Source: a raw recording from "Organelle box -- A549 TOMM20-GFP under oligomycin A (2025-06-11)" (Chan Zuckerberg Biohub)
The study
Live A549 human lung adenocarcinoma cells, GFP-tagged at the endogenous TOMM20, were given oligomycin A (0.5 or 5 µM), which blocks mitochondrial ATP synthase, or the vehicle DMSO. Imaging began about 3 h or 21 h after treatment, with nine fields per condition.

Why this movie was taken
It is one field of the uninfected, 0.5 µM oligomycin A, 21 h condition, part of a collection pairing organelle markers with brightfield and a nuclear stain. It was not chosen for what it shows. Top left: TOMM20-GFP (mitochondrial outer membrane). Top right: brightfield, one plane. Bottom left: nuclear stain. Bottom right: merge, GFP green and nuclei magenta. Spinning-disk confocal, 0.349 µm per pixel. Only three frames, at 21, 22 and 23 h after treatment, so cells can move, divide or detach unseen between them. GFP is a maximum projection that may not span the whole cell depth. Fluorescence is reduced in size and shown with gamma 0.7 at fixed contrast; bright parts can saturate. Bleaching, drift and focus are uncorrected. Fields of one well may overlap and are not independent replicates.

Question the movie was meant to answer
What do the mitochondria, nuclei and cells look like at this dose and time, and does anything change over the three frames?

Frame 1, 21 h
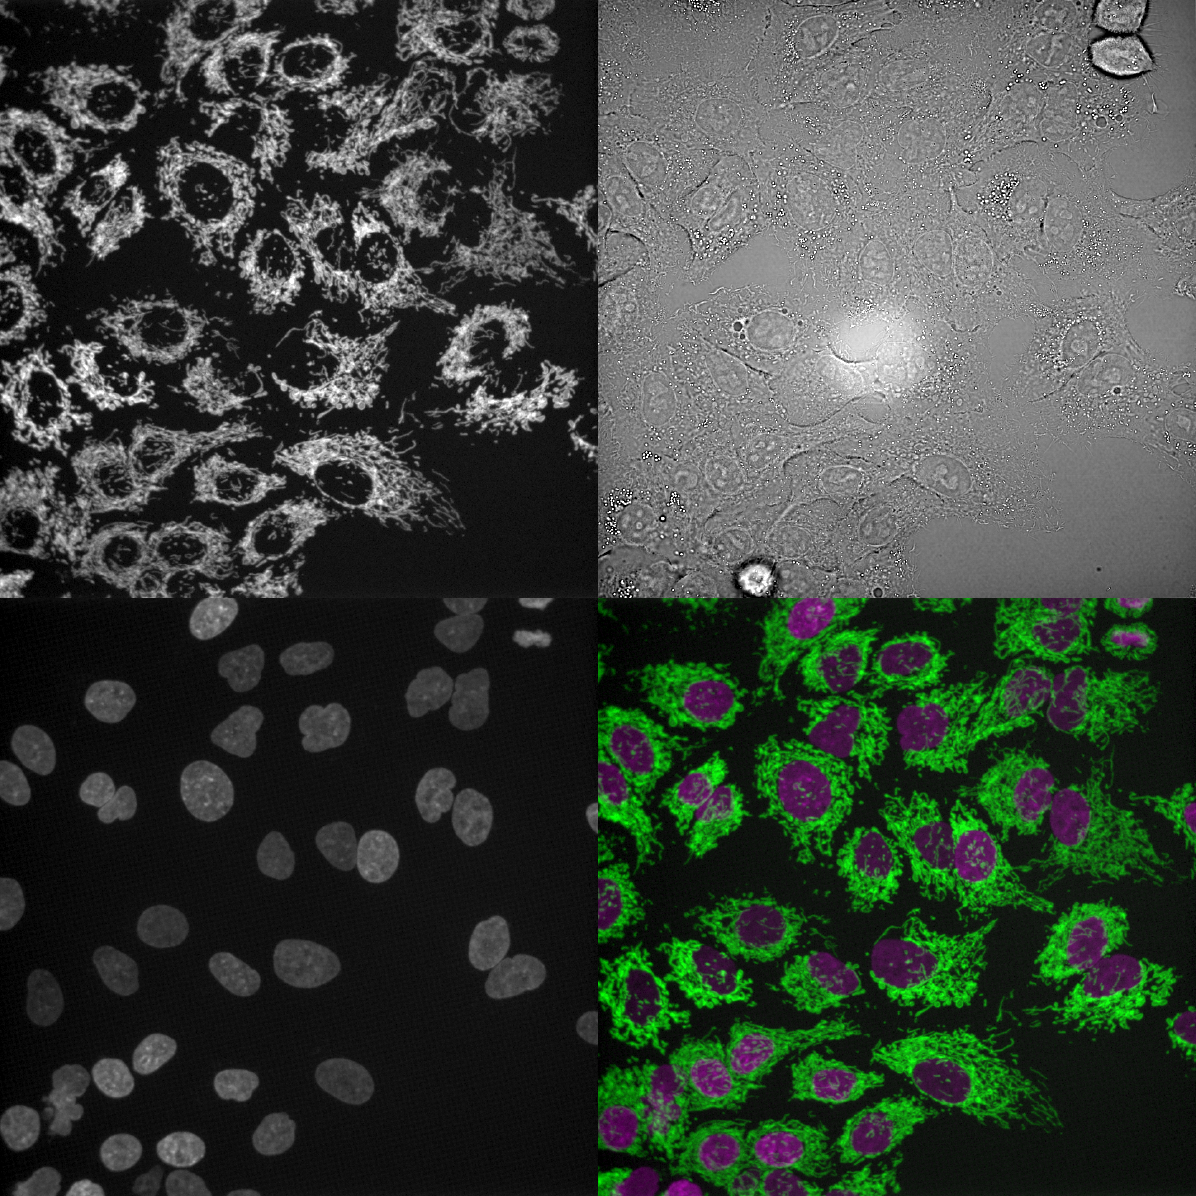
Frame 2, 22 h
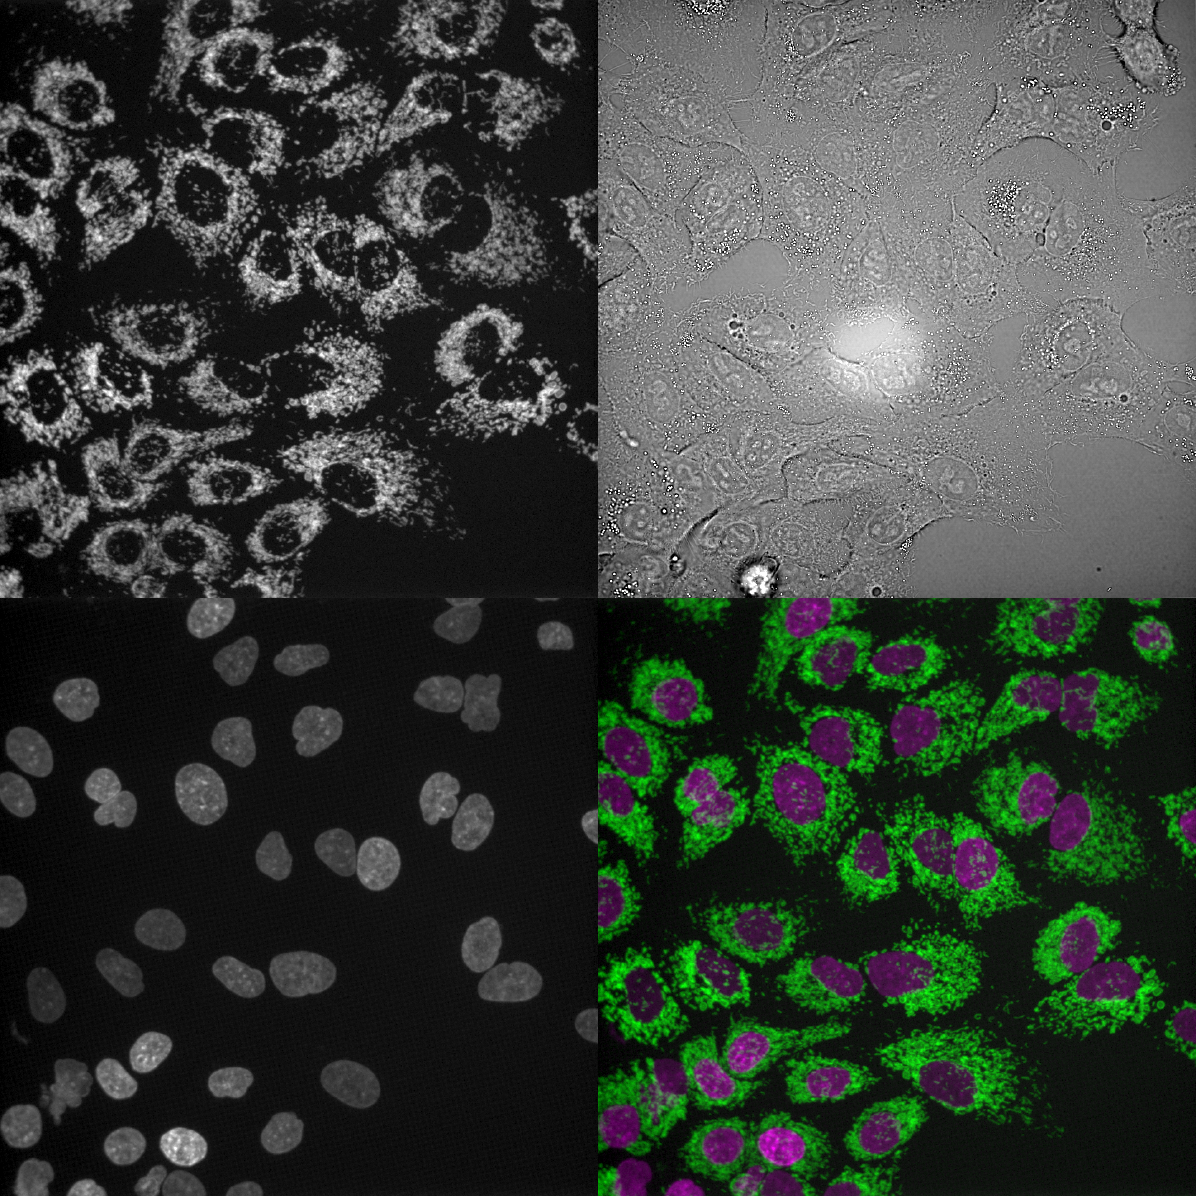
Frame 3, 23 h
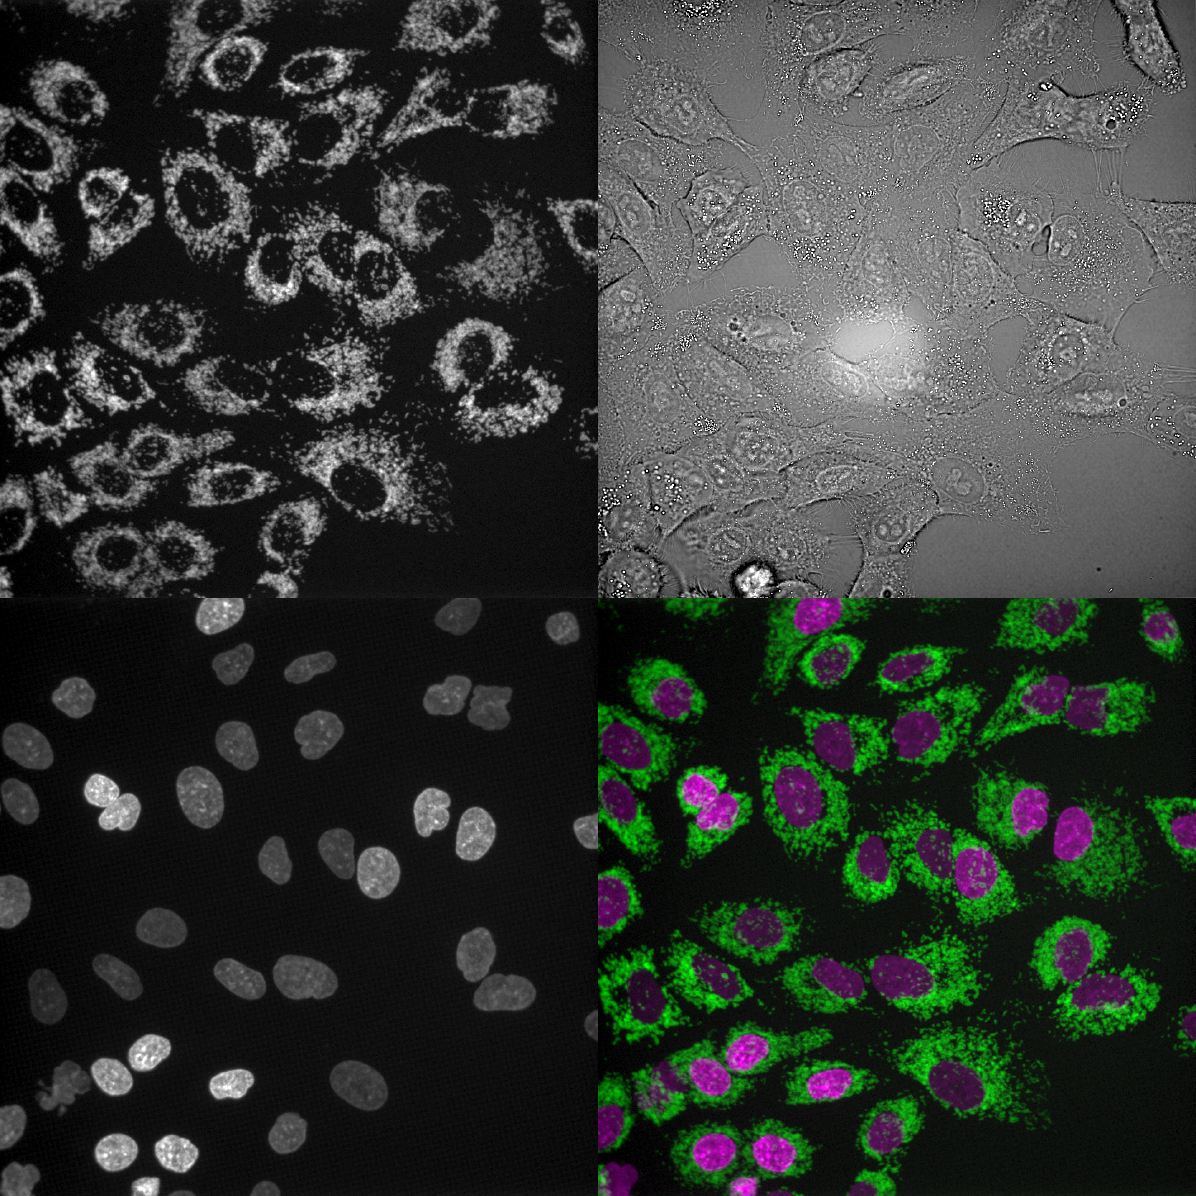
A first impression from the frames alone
Mitochondria fragment almost together within an hour of the first image and do not re-fuse. Seen: at 21 h many cells hold dense tubules and some long filaments. By 22 h almost all hold short rods, dots and small rings, and at 23 h they still do. Cells differ in size, spread and nuclear stain, yet they change within the same interval. Known: the DMSO field and the 3 h fields also shorten after their first image, so oligomycin is not required. Inference: a shared trigger such as light plus nuclear dye, or a handling or temperature shift, drives fission or shape collapse. Mitochondria with blocked ATP synthase may be closer to the threshold, since break-up looks more complete here.

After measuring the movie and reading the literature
Mitochondria break up during imaging, even without drug
Within one hour of the first image supplied, the thread-like mitochondria of 30 of 34 followed cells became more broken up, but a weaker version appears in 39 of 54 cells given no drug, so damage from the imaging session is the likely cause, although no unilluminated control exists to prove it.

First, what is missing: no field was left unilluminated, undyed or given a different light dose, so what triggers this change is inferred, not tested.

What is seen is clear in this field of A549 cells. Long tubular mitochondria at the first supplied image are short rods, dots and small rings one hour later. In 30 of 34 matched cells the network has more separate pieces per unit length, 1.43-fold on average [1.25-1.61], with no clear further change in the next hour (1.07 [0.96-1.17]). Simulated bleaching leaves the measure unchanged and mild blur raises it only from 33 to 37, against 53 observed. The movie is a maximum projection of uncertain depth, reduced in size; that could exaggerate breaks in thickening cells, but flat edges with visible filaments also change.

Other measures are less kind. Isolated-object length has an unchanged median, and its mean largely recovers by the third image. Mean branch length moves little. 'Do not re-fuse' is therefore narrowed to 'no clear reversal in connectivity over one more hour'.

It is not an oligomycin response as such. All five other movies rise in the same interval, including 20 of 29 and 19 of 25 vehicle cells, although more weakly, and in the 21 h vehicle field the rise is not established at the third image (1.15 [0.97-1.33]). Wells treated 3 h or 21 h earlier change in the same interval, which points to the imaging session (inference).

Fading GFP, rising nuclear stain and smaller nuclei in all six fields, and rounded or blebbing cells in the 3 h vehicle and 0.5 µM fields fit injury. A larger rise at field centre than edge weakly favours light. Against a dye mechanism, stain rise does not predict break-up per cell, and the strongest signs of injury come after it. I put light, with or without dye, at 60%; a temperature or medium shift is the main rival. The record mentions four imaging rounds from about 20 h, so the first frame may not be the first exposure.

Sensitisation is only a lead: three 0.5 µM fields (1.43, 1.62, 1.68) exceed two vehicle fields, but 5 µM (1.25) does not. Complex V inhibitors are known to fragment mitochondria and cleave OPA1 in HepG2 (PMC10247858). Light-induced fragmentation (PMC6277708) and mitochondrial rounding (PMC8161535) are in print. Whether this is DRP1 fission, failed fusion or swelling cannot be told. The practical message: do not read later frames of these six fields as drug effects on mitochondrial shape.

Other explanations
1. Temperature, CO2, medium or dye-addition shift at the session, about 15%: equally shared and drug-independent. Cold-induced fission in endothelial cells took 3 h at 4 °C and re-fused on rewarming, in another cell and a stronger cold, so not excluded. Untested.
2. Oligomycin alone acting at 21-22 h, about 3%: DMSO also changes, 3 h and 21 h wells change in the same interval, and 0.5 µM networks at frame 1 (31-33 pieces per 1000 px) are not more broken than DMSO (32-36).
3. Oligomycin lowers the threshold (a modifier that can coexist with the main explanation), about 15%. For: 0.5 µM 1.43, 1.62, 1.68 vs DMSO 1.19, 1.24. Against: 5 µM gives 1.25, so no dose order; 3 fields in 2 wells vs 2 fields in 2 wells; density and starting state differ.
4. Focus, bleaching, projection or threshold artefact: about 5% for the main movie, more for the weak DMSO and 5 µM rises. Bleaching alone does nothing; mild blur raises the count about 5-12% in nulls, below the 28-33% field rises there. Cells thickening within a maximum projection of limited depth could add to it.
5. Swelling or ring formation without division contributes, about 35% (coexists): rings are seen, and outer-membrane signal at this resolution cannot separate this from DRP1 fission.

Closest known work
Nearest for the shared effect: PMC6277708 (opened at passages). 12 h of blue light fragments tubular mitochondria in R28 cells and Mdivi-1 prevents it. Same: light and fragmentation. Differs: LED light, hours, no drug, and light was controlled.

Nearest for sensitisation: PMC10247858 (opened at passages). HepG2, MitoTracker Red, Hoechst; oligomycin for up to 24 h fragments mitochondria, complex V inhibitors raise membrane potential and cleave OPA1. Differs: drug vs vehicle, not successive images; here 0.5 µM cells are not more fragmented than DMSO at frame 1.

PMC8161535 (opened at passages): illumination swells mitochondria into round hollow structures; dyes, super-resolution.
PMC11853634 (opened at passages): light-made pearl-necklace mitochondria with red dyes and restricted fission.
PMC12738901 (opened at passages): near-UV delays mitosis at 0.6 J/cm2; mitochondrial shape not reported in the passages read.
PMC11468280 (opened at passages): Hoechst inhibits proliferation at 57 nM; its authors cannot exclude phototoxicity at high-resolution objectives.
PMC8802553 (opened at passages): cold-induced fission with donuts, re-fused on rewarming.

What is left as new: only a caution about this dataset, and an unproven hint of sensitisation at 0.5 µM.

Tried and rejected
Isolated-object length: median unchanged, mean and long fraction recover at frame 3; reported as evidence against persistence, weak because it samples few objects. Nuclear-stain rise as a per-cell predictor: no consistent correlation. Mean branch length and high-frequency ratio: little change or opposite to expectation. Coherence: clear fall only in the two 0.5 µM 21 h fields; small or reversed by frame 3 elsewhere. Oligomycin passages in PMC5346411: no match. A further literature search was refused, limit reached.

